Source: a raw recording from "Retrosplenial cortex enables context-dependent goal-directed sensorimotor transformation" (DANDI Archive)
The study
Thirsty head-fixed mice learn to lick for water within 1 s of a 3 ms whisker deflection, but only during one of two background noises, which alternate every 20 trials; licking after a tone is always rewarded. The authors ask how context changes the flow of cortical activity from sensation to movement.

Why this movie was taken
It is one of many recordings, not chosen for its content, so it may be uneventful. Awake mouse RD045, left dorsal cortex through the cleared skull, widefield; single cells are not resolved. GCaMP6f in layer 2/3 excitatory neurons (line inferred): brighter means more population calcium, but blood volume also alters brightness. One dF/F panel, black -1.3%, white +3.1%, relative to each pixel's 25th percentile; no haemodynamic, motion or bleaching correction stated. Anterior right, lateral up, midline at bottom; possibly rotated or mirrored. Top right corner is outside the brain and can flicker. Approximate sites (x from left, y from top, %): whisker S1 (36,42), whisker S2 (34,26), tongue/jaw S1 (61,41), tongue/jaw M1 (74,52), anterolateral motor (80,66), whisker M1/M2 (70,81), retrosplenial (43,90). 200 frames, 0.15 s each (15 raw frames averaged), 0-29.85 s; pixels 27.8 µm, enlarged 2x. Pink noise (whisker rewarded). Whisker deflections at 2.9 and 13.9 s, no-stimulus trial at 24.7 s; no lick response in any. Other movements are not listed.

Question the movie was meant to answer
Does cortical fluorescence change around the whisker deflections, the no-stimulus trial or at other times, and where and in what order?

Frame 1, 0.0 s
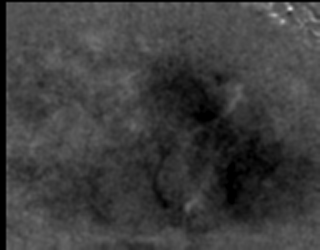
In this awake, thirsty mouse, layer 2/3 excitatory neurons across the left dorsal cortex carry GCaMP6f, so each patch of signal reports the summed calcium of many cells and their neuropil. A whisker deflection normally drives brainstem and thalamus, then whisker S1 and S2 within tens of milliseconds. Activity can then spread to whisker motor cortex and, when the animal licks, to the tongue/jaw and anterolateral motor areas. Pink noise is playing, so a deflection now predicts water if the mouse licks. The experiment asks whether that context lets the sensory signal reach motor cortex; at 0.15 s per frame, the fast S1-to-S2 step will probably merge.

No stimulus has arrived yet, and the cortex is near its low baseline but not uniform. Whisker S1, S2 and the posterior cortex sit at mid-level, with no focal activation. A band from tongue/jaw S1 through tongue/jaw M1 to anterolateral motor cortex lies lowest, below its own 25th percentile. The orofacial network is probably quiet, with little ongoing mouth movement, but extra blood volume left by earlier activity could also dim it. The thin curved lines and streaks crossing areas look like vessels, evidence that blood contributes to this signal.

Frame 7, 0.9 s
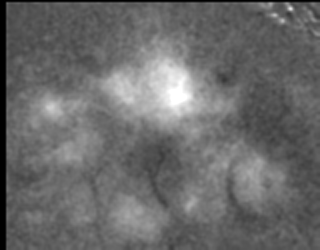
The cortex produces a spontaneous burst of activity, about 2 s before the first whisker deflection. Patches of somatosensory cortex take turns: by 0.3 to 0.5 s calcium rises between the whisker and tongue/jaw S1 sites, fades into a diffuse signal at 0.6 s, then returns more strongly at 0.8 s, further anterior beside tongue/jaw S1. By 0.9 s that focus saturates the scale, and weaker patches appear near whisker S1/S2, in posterior cortex, near retrosplenial cortex and around anterolateral motor cortex.

The focus gains about 1% in a single frame at one confined site, which fits population firing better than blood volume. Breadth or size alone would not settle this: calcium-insensitive GFP also changes by about 1% when mice move, because blood volume alters the light (PMC12119086). The quick reversal beside tongue/jaw S1 also weakens the idea that lingering blood explained its earlier dimness. The mouse may be moving its face or whiskers, with sensory feedback driving S1, but ongoing internally generated activity could look similar. The near-simultaneous late patches give no clear sensory-to-motor order.

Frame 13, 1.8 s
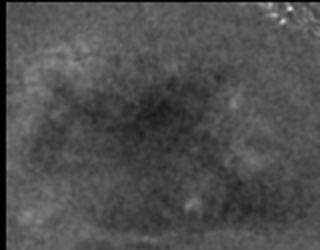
The spontaneous burst spreads and then collapses within about 1 s, still before any whisker deflection. At 1.1 s calcium extends from the focus beside tongue/jaw S1 into more medial frontoparietal cortex, while the anterolateral motor patch stays raised. By 1.2 s most of the dorsal cortex is moderately elevated and the motor patch is already fading. A late focus appears at 1.4 s in posterior-lateral cortex behind whisker S2, possibly auditory or association cortex, and fades by 1.8 s. Pink noise was already playing, so its onset cannot explain this.

Distorted texture near the anterolateral edge at 1.1 s suggests brief brain motion, favouring a spontaneous movement, though not identifying it.

Somatosensory and medial frontal cortex then drop below their earlier level from 1.5 s. GCaMP6f decay and reduced firing probably start the fall, and activity-evoked blood volume could deepen it. The coming deflection may therefore meet a cortex that is not at a neutral baseline.

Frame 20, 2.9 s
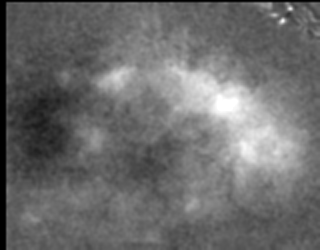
Orofacial cortex becomes active again before the whisker moves. Calcium is still low at 2.0 s, with a faint rise near tongue/jaw M1 at 2.1 s. Tongue/jaw S1 and the somatosensory cortex beside it then jump by about 1.3% within one frame, at 2.2 to 2.3 s, and by 2.4 s a continuous band runs from near whisker S2 through tongue/jaw S1 and M1. It strengthens toward anterolateral motor cortex by 2.7 s and peaks at 2.9 s between the tongue/jaw sites, while posterior cortex, probably visual, darkens.

The jump comes about 0.6 s before the deflection, so the whisker cannot have started it. Somatosensory cortex rises most steeply and the frontal end of the band gains later, an order that sensory feedback from a jaw or tongue movement could produce, as could internal preparation to lick. Neither is shown here.

The 2.9 s frame may include the deflection's first milliseconds, but the whisker S1 site stays unremarkable. A small new patch lies behind and medial to it, but a similar one came and went there at 2.0 s, so it is weak evidence of an evoked response.

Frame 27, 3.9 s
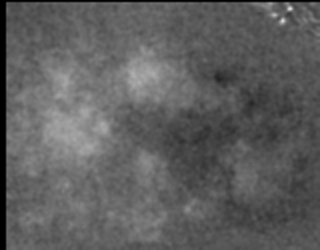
Orofacial cortex dips just after the deflection and then fires a much larger burst, but whisker cortex does not lead it. At 3.0 s, the first full frame after the deflection, tongue/jaw S1, M1 and anterolateral motor cortex fall together by about 0.8%, while whisker S1 hardly changes. In mice trained to delay licking, a whisker deflection briefly suppresses tongue/jaw cortex (PMC8285666), but an ordinary pause in a spontaneous bout would look the same. By 3.1 s calcium saturates from tongue/jaw S1 through M1 toward anterolateral motor cortex. In that frame posterior, probably visual, cortex also rebounds by 1.4%, probable limb and near-retrosplenial cortex rise by 1% or more, and whisker S1 by 0.5%, so no order is resolved.

This surge, 0.15 to 0.4 s after the deflection, would fit a whisker-triggered response or startle, but the pre-deflection rise makes a continuing spontaneous bout equally plausible. No lick response was scored, so any movement was perhaps a jaw movement or an incomplete lick.

The burst holds at 3.3 s and has largely faded by 3.6 s. By 3.9 s orofacial cortex is dim, perhaps deepened by delayed blood volume, while posterior, probably visual, cortex and a patch anterior to whisker S2 are moderately raised.

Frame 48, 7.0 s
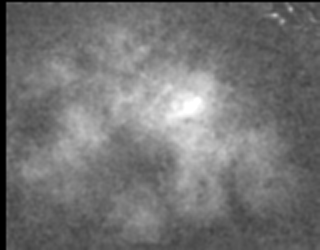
With no stimulus, frontal and then medial-posterior cortex fire briefly, the cortex sinks into a deep trough, and a new burst starts in whisker cortex. Orofacial and anterolateral motor cortex pulse on, off and on between 4.0 and 4.6 s, with a focus between whisker S2 and tongue/jaw S1 at 4.5 s; by 5.0 s both have faded.

Tongue/jaw M1 and anterolateral motor cortex then dim, but at 5.2 s an oblique band from posterior cortex through probable limb cortex toward whisker motor cortex rises by about 0.8% and is gone within 0.3 s. Slight texture at the anterolateral edge suggests some brain motion with it. By 6.0 s the low spreads over most of dorsal cortex, deepest near the motor sites where the earlier bursts were strong, so delayed blood volume probably adds to reduced firing.

At 6.6 s a modest patch appears between whisker S1 and S2. It is strong by 6.8 s, with weaker patches in whisker motor and near-retrosplenial cortex, and by 6.9 s whisker S1 is near its peak while tongue/jaw S1 and motor cortex are still low. By 7.0 s tongue/jaw S1 saturates. Whisker cortex thus leads orofacial cortex by about 0.3 s without a deflection. A self-generated whisker movement followed by a face movement is plausible, but unverified.

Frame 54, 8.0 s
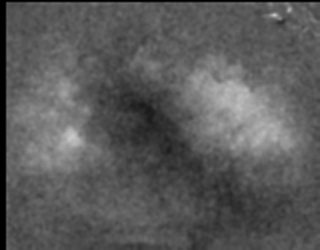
The spontaneous burst peaks, then its active territory moves from a broad somatosensory-frontal pattern into the lateral orofacial network, again with no deflection. At 7.2 s calcium saturates around tongue/jaw S1 and reaches medially toward whisker motor cortex, while posterior, probably visual, cortex, near-retrosplenial cortex and anterolateral motor cortex rise in the same frame, so the activity that began in whisker cortex now covers most of dorsal cortex.

Decay is uneven. Tongue/jaw S1 fades from 7.4 s and the retrosplenial patch with it, but posterior cortex stays raised and medial frontal cortex holds until 7.7 s. By 7.8 to 8.0 s a band from tongue/jaw S1 past M1 strengthens at its anterior end, so new firing must be arriving there; a later jaw or tongue component of one movement bout is a plausible, unverified cause.

Meanwhile a trough opens from the anterior side of whisker S1 toward whisker motor cortex. Decaying calcium, reduced firing and blood volume arriving about 1 s after onset could all contribute, but uncorrected fluorescence cannot separate them.

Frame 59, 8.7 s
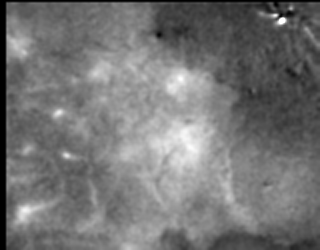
The orofacial bout ends, and somatosensory cortex starts another burst with no deflection. Activity around tongue/jaw M1 dips at 8.1 s, rebounds anteriorly at 8.2 s and fades by 8.4 s, while whisker S1 and medial frontal cortex sink into a trough deepest medial to tongue/jaw S1.

At 8.6 s calcium jumps by up to 2.5% in a focus just lateral and posterior to tongue/jaw S1, and the former trough rises with it. By 8.7 s a larger focus fills that trough, probably limb somatosensory cortex, with a broad rise toward whisker S1. The lateral focus peaks first, but this order spans only one frame.

Brain displacement begins in the same 8.6 s frame: dark edges near the midline, a bright spot at the posterior-lateral margin, then sharp vessel-like streaks and small posterior spots. It contaminates the jump, and the lateral anterior darkening cannot be read as silencing. In another recording of this mouse, the same displacement and a strong signal in the same probable limb territory accompany its scored licks. Unscored licking is therefore as plausible a cause as a vigorous body movement, with motor-related input and sensory feedback driving these areas, but neither was observed directly.

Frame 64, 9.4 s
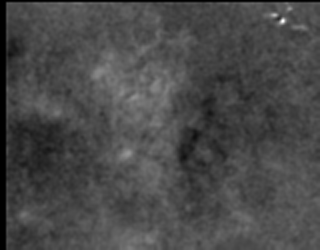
Limb somatosensory cortex, the probable site medial to tongue/jaw S1, sustains its burst to 9.2 s and then shuts down within about 0.3 s. The small posterior spots and medial dark edges fade by 9.0 to 9.2 s while this focus stays broad and strong, so brain displacement alone does not explain it; prolonged sensory feedback from licking or a body movement is the best guess.

The lateral focus fades first, from 8.9 s. Activity also appears behind whisker S1 at 9.0 s and lies further posterior by 9.2 s, perhaps successive recruitment of association or visual cortex. A small spot medial to whisker S1 and a patch near whisker S2 outlast the main focus.

The collapse begins on the anterior side, leaving a trough with dark, vessel-like marks at 9.4 s. Such a steep fall probably combines the end of firing with arriving blood volume or the brain resettling. Orofacial cortex stays dim, though residual distortion there still prevents reading silence.

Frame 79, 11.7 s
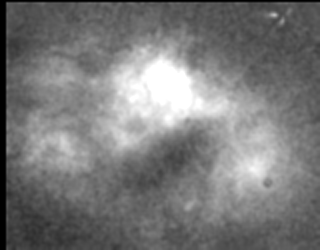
After its burst, limb somatosensory cortex sinks into the movie's deepest trough so far, and then a different network fires, still without a deflection. The trough is centred where the burst was strongest by 9.9 s, and by 10.5 s it spreads over much of central somatosensory cortex, toward whisker S1. It grows over about a second after the burst ended and has dark, vessel-like branches along its edge at 9.9 s, so delayed blood volume probably adds to reduced firing. It saturates the scale, hiding its true depth.

A small focus at the auditory site brightens briefly at 10.8 s, with no stimulus listed. By 10.9 s calcium rises in the trough's lateral part, between whisker S1 and tongue/jaw S1, and in anterolateral motor cortex, with no order resolved. The somatosensory focus saturates by 11.4 s, then expands toward whisker S1 by 11.7 s. Posterior, probably visual, cortex flashes on for one frame at 11.2 s and returns at 11.7 s, so it is recruited in pulses. Limb cortex recovers but stays lowest, so this burst spares it, or lingering blood masks its activity. A face or whisker movement would fit better than another limb-dominated bout, but none was observed.

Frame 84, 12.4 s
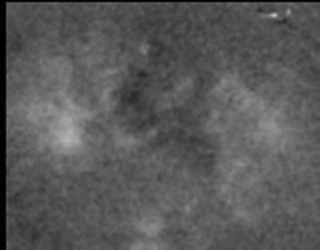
The somatosensory burst ends in two stages, still 1.5 s before the next deflection. Its core between whisker S1 and tongue/jaw S1 fades first, leaving an uneven rim by 11.8 s, including a curved band along the medial edge of whisker S1. The core may stop firing earlier, or early blood volume may dim it most where activity was strongest.

Other areas keep separate time courses. A patch near retrosplenial cortex appears at 11.8 s and peaks at 12.0 s, when tongue/jaw S1 and anterolateral motor cortex also brighten, while posterior, probably visual, cortex peaks at 12.3 s. This suggests later association or visual recruitment, not one shared decay. Limb cortex recovers, as expected if lingering blood clears.

Between 12.3 and 12.4 s, most remaining somatosensory and motor signal drops within one frame, and a new trough opens anterior to whisker S1. GCaMP6f decay alone should be slower; fine arcs and streaks suggest brain displacement contributes. The posterior and near-retrosplenial patches outlast this drop.

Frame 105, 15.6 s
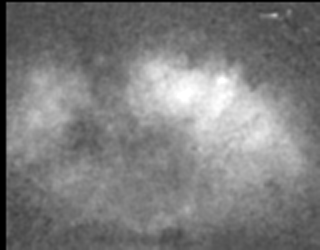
The second whisker deflection meets a depressed cortex, and somatosensory cortex jumps within a frame of it; a large orofacial burst follows only after a second. By 12.9 s the earlier burst's core, between whisker S1 and tongue/jaw S1, is a deep trough with branching dark lines while cortex between tongue/jaw S1 and M1 fires. At 13.5 s that firing has faded and the trough has widened, with a second near anterolateral motor cortex; delayed blood volume probably adds to reduced firing.

In the first full frame after the deflection, from 13.95 s, calcium rises by 1.7% between whisker S1 and tongue/jaw S1, 1.1% at whisker S1, 0.6% at whisker S2 and 0.8% at anterolateral motor cortex. So fast and local a change fits firing better than trough recovery, and in other mice of this dataset whisker S1 and S2 rise at the same delay. A small evoked response is therefore likely, but not proven: the peak lies off the whisker sites, and the signal only returns to baseline. Whisker motor cortex gains just 0.4% at 14.1 s, and no strong motor surge follows.

By 15.0 s foci appear posterior to tongue/jaw S1 and in anterolateral motor cortex; by 15.6 s a strong band joins them as posterior cortex rises. This is too late for a direct sensory response. Spontaneous orofacial activity is plausible; late licking is less so, because the brain displacement seen when this mouse licks elsewhere is absent.

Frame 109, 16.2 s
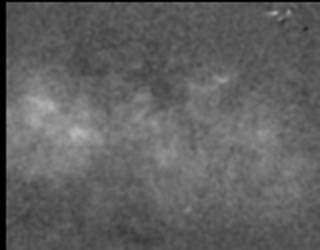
The orofacial burst moves medially and forward, then ends within about 0.3 s, about 2 s after the deflection. Cortex near tongue/jaw S1 fades first, while by 15.8 to 15.9 s calcium becomes strongest between the tongue/jaw S1 and M1 sites and a second focus brightens in frontal cortex anterior to anterolateral motor cortex. Medial cortex, including the earlier trough, rises moderately too. Such growth beside decay indicates fresh firing; a jaw or tongue movement recruiting wider motor cortex is plausible, but unverified.

From 15.9 to 16.2 s the anterior signal collapses, faintly deepest just posterior to tongue/jaw S1, where the burst had peaked. Ended firing and GCaMP6f decay probably explain most of it, with arriving blood volume perhaps adding.

Posterior cortex keeps its own timing: one focus persists, and the formerly dark area behind and medial to whisker S1 brightens by 16.1 s and outlasts the frontal activity. This again suggests later visual or association recruitment.

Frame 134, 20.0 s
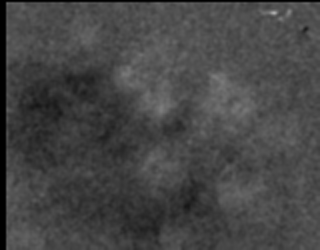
With no new stimulus, the cortex goes through a trough, a burst in whisker cortex, a strong orofacial surge and another trough. By 16.8 s the posterior activity has gone. An oblique trough runs past tongue/jaw S1 toward M1, where the orofacial burst was strong about 1 s earlier, as expected if delayed blood volume adds to reduced firing.

From 17.1 s calcium rises together between whisker S1 and S2 and at tongue/jaw S1, and by 17.4 s across medial frontal cortex, including whisker motor cortex. At 17.6 s the whisker stripe and whisker motor cortex hold while tongue/jaw S1 dims. Then tongue/jaw S1, M1 and anterolateral motor cortex surge together at 17.7 s, by more than 1% at both tongue/jaw sites, and tongue/jaw S1 saturates by 17.9 s. A bout of whisking that passes into a jaw or tongue movement would explain this sequence, but neither is observed.

By 18.0 s tongue/jaw S1 has collapsed while the whisker stripe and posterior, probably visual, cortex are strong and a near-retrosplenial patch appears, again suggesting later posterior recruitment. Posterior firing persists at 18.8 s beside a new focus behind tongue/jaw S1, as a trough opens between whisker S1 and S2. By 19.4 s nearly all has faded, and by 20.0 s posterior cortex is deeply depressed, with only modest patches around orofacial and whisker motor areas.

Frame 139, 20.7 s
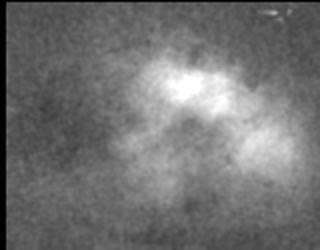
Orofacial cortex starts another spontaneous burst, almost 7 s after the last deflection. By 20.3 s calcium rises in somatosensory cortex just posterior to tongue/jaw S1 and, more weakly, in anterolateral motor cortex. The somatosensory patch was already faint at 20.1 s, but one frame is weak evidence that it leads. The signal builds slowly until 20.6 s, then surges by 20.7 s, when activity saturates around tongue/jaw S1 and strengthens between M1 and anterolateral motor cortex. Strong recruitment of both sites fits a jaw or tongue movement, though none was observed.

Medial somatosensory or parietal cortex joins with a distinct focus at 20.6 s that becomes more diffuse by 20.7 s, while probable limb cortex medial to tongue/jaw S1 rises much less.

Posterior, probably visual, cortex darkens as one rounded territory at 20.3 to 20.4 s, gains more than 1% in a single frame at 20.6 s, then dims again at 20.7 s. Blood volume should usually change more slowly, so lingering blood alone is a poor explanation for this trough; a brief, coordinated pause in firing is plausible.

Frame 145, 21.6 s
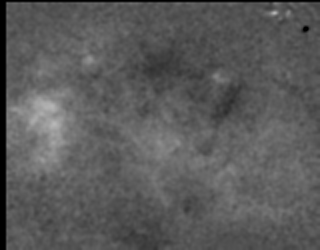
The orofacial burst ends in two pulses, and activity then passes to posterior, probably visual, cortex. At 20.9 s calcium saturates around tongue/jaw S1 and between tongue/jaw M1 and anterolateral motor cortex. Both sites drop sharply together at 21.0 s, rebound at 21.1 s and fade by 21.5 s. Blood volume is usually too slow for this dip. Posterior cortex rises as they fall, which argues against a global brightness change. Paired firing bouts, perhaps from repeated jaw or tongue movements, fit, but 0.15 s averaging could hide a faster licking rhythm. The brain shows no clear displacement here, unlike when this mouse licks in another recording, so small orofacial movements fit better than full licks.

Posterior cortex was still partly low at 20.7 to 20.9 s. It now keeps separate foci to 21.6 s, long after the orofacial fall, again suggesting later visual or association recruitment.

By 21.6 s an oblique trough between tongue/jaw S1 and M1, and a patch lateral and posterior to tongue/jaw S1, darken, probably as firing stops and blood volume arrives.

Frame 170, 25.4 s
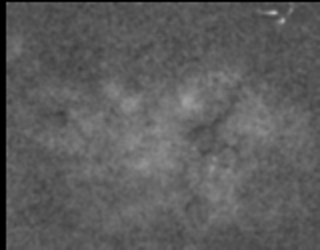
Orofacial cortex goes through a deep, short trough after its burst, then the cortex settles into weak, distributed activity that spans the no-stimulus trial. At 22.2 s the low forms an arc from behind tongue/jaw S1 through M1 to anterolateral motor cortex. It covers the sites that had fired about 1 s earlier, as expected if delayed blood volume adds to reduced firing, and it has mostly cleared by 22.8 s.

Posterior, probably visual, cortex stays active, but its focus shifts anteriorly and medially by 22.8 s and leaves a dark patch near its earlier site. A local burst-then-trough sequence would explain this.

By 23.4 s a moderate rise spans most of dorsal cortex. Foci behind tongue/jaw S1 and in lateral frontal cortex are still present at 24.1 s. The somatosensory and motor sites then stay level through the no-stimulus onset, changing by less than 0.2% in the next frame; near-retrosplenial cortex alone recovers briefly from a dip. The trial therefore has no clear cortical signature. By 25.4 s frontal and posterior activity has weakened, leaving a modest tongue/jaw S1 focus. The branching dark line beside it is probably a vessel.

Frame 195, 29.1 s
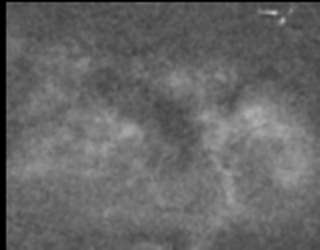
Somatosensory cortex and then the orofacial network fire two more bursts after the no-stimulus trial, with nothing delivered to trigger them. At 25.9 s calcium rises weakly just posterior to tongue/jaw S1, and by 26.6 s the focus lies further back toward whisker S1, with weaker patches medially and in whisker motor cortex. A face or whisker movement would fit, but none was observed. This weak burst has faded by 27.3 s.

By 27.9 s posterior, probably visual, cortex is depressed. The second burst starts at the front: by 28.2 s calcium is strong in lateral frontal cortex around tongue/jaw M1 and in a spot lateral to tongue/jaw S1. Only by 28.5 s does the band extend back through tongue/jaw S1 to cortex anterior to whisker S2. Frontal motor cortex thus leads somatosensory cortex by about 0.2 to 0.3 s, as motor output followed by sensory feedback could do. At 28.6 to 28.8 s a posterior-medial focus flares, and by 29.1 s posterior cortex has recovered while frontal patches outlast tongue/jaw S1.

The trough medial and posterior to tongue/jaw S1 was already low during this band and lies on its flank, so blood volume following local firing explains it poorly; reduced firing is plausible. The thin line beside whisker motor cortex is probably vascular.

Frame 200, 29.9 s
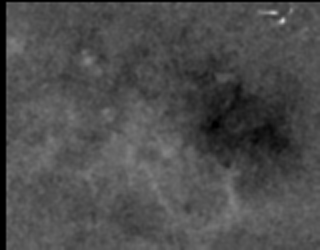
The orofacial network fires one last short pulse, then sinks into a trough with no stimulus. At 29.3 s calcium brightens just lateral to tongue/jaw S1, near anterolateral motor cortex, near retrosplenial cortex and in posterior cortex together, giving no order, and most of this fades by 29.4 s. From 29.6 s a low opens between tongue/jaw S1 and M1, reaching toward anterolateral motor cortex and deepening until 29.9 s. It follows the 28.5 s band by just over a second and contains dark, vessel-like lines, so delayed blood volume probably adds to reduced firing.

Probable limb somatosensory and parietal cortex instead rises to 29.7 s, partly filling the earlier flank trough, then drops within a frame. A mild return of the marginal bright spot at 29.6 to 29.7 s suggests slight brain movement, so a brief local burst with a small movement is plausible, but displacement may have added to it.

Across the movie, spontaneous bursts dwarf any response to the two deflections. The second deflection is followed at once by an abrupt somatosensory rise that is probably evoked; the first is hidden in an ongoing bout. Neither is followed by a clear whisker-to-motor sequence, although some spontaneous bursts do start in whisker cortex.

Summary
Layer 2/3 excitatory populations in this awake mouse fire in brief bursts across distinct networks, whose GCaMP6f calcium rises over tenths of a second. Most bursts have no delivered trigger. Tongue/jaw S1, tongue/jaw M1 and anterolateral motor cortex often surge together (3.1, 15.6, 17.7, 20.7 s), fitting unobserved jaw or tongue movement. Other bursts favour somatosensory cortex between whisker S1 and tongue/jaw S1 (11.4-11.7 s) or probable limb cortex (8.7-9.2 s). Some have an order: whisker S1/S2 leads tongue/jaw cortex by about 0.3 s at 6.7-7.0 s, whisker and whisker motor cortex are active before the orofacial surge of 17.7 s, and frontal motor cortex leads tongue/jaw S1 at 28.2-28.5 s. Posterior, probably visual, cortex often stays active after the anterior burst ends (12.3, 16.2, 18.0, 21.6 s).

Many active territories then fall below baseline within about a second (9.9, 12.9, 16.8, 22.2, 29.9 s). Ended firing, calcium decay and probably delayed blood volume contribute, and brain motion distorts some transitions, most clearly at 8.6-9.0 s. In a calcium-insensitive GFP mouse of this dataset the signal swings over a similar range, but local rises are usually much smaller from frame to frame. Fast, focal rises are therefore the best evidence of firing here, and the size of slow changes is not.

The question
The movie answers partly. Cortical fluorescence changes at many times. After the deflection at 13.9 s, the first full frame shows an abrupt rise of 1.7% between whisker S1 and tongue/jaw S1, 1.1% at whisker S1 and 0.6% at whisker S2. At the first of these sites it is the largest one-frame rise of the movie, and at whisker S1 the third largest. Deflections in other mice of the dataset raise whisker S1 and S2 at the same delay. It is probably evoked, but it comes during a deep trough, and another recording of this mouse shows little at the same delay. No strong motor surge follows; the burst at 15.0-15.6 s is too late for a direct sensory response.

Around 2.9 s, orofacial cortex is already active from about 2.3 s. It dips at 3.0 s and surges with much of dorsal cortex at 3.1 s, without whisker S1 leading, so a triggered response cannot be separated from the ongoing bout. The no-stimulus trial at 24.7 s has no clear signature. No whisker-to-motor sequence follows either deflection, and averaging with only two deflections could hide small, fast responses.

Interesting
1. The deflections meet different cortical states: an active orofacial bout at 2.9 s, a depressed cortex at 13.9 s, when a fast somatosensory rise appears without a lick. Ongoing state could decide whether sensory activity reaches motor cortex. I have low confidence from two trials; sorting many trials by prestimulus activity and filmed movement would test it.

2. The only strong displacement of the brain, at 8.6-9.0 s, comes with a probable limb-cortex focus. In another recording of this mouse, scored licks show the same displacement and a strong signal in that territory. This bout may be unscored licking, whereas the larger orofacial bursts, without such displacement, may be smaller jaw movements or no movement. Confidence is moderate; face video and the lick sensor outside trials would test it.

3. Posterior cortex behaves partly independently of orofacial cortex. It is dark while orofacial cortex surges at 20.7 s, yet rises as it falls at 21.0 s and outlasts it. The timing difference is fairly secure, its cause is not; retinotopic mapping, face video and lagged correlations would test it.

4. Troughs often match earlier bursts in place, but the one at 28.5 s flanks the active band. Blood volume could dominate the matched troughs and reduced firing the flanking one. Confidence is moderate for the first, low for the second; simultaneous haemodynamic imaging and electrophysiology would separate them.

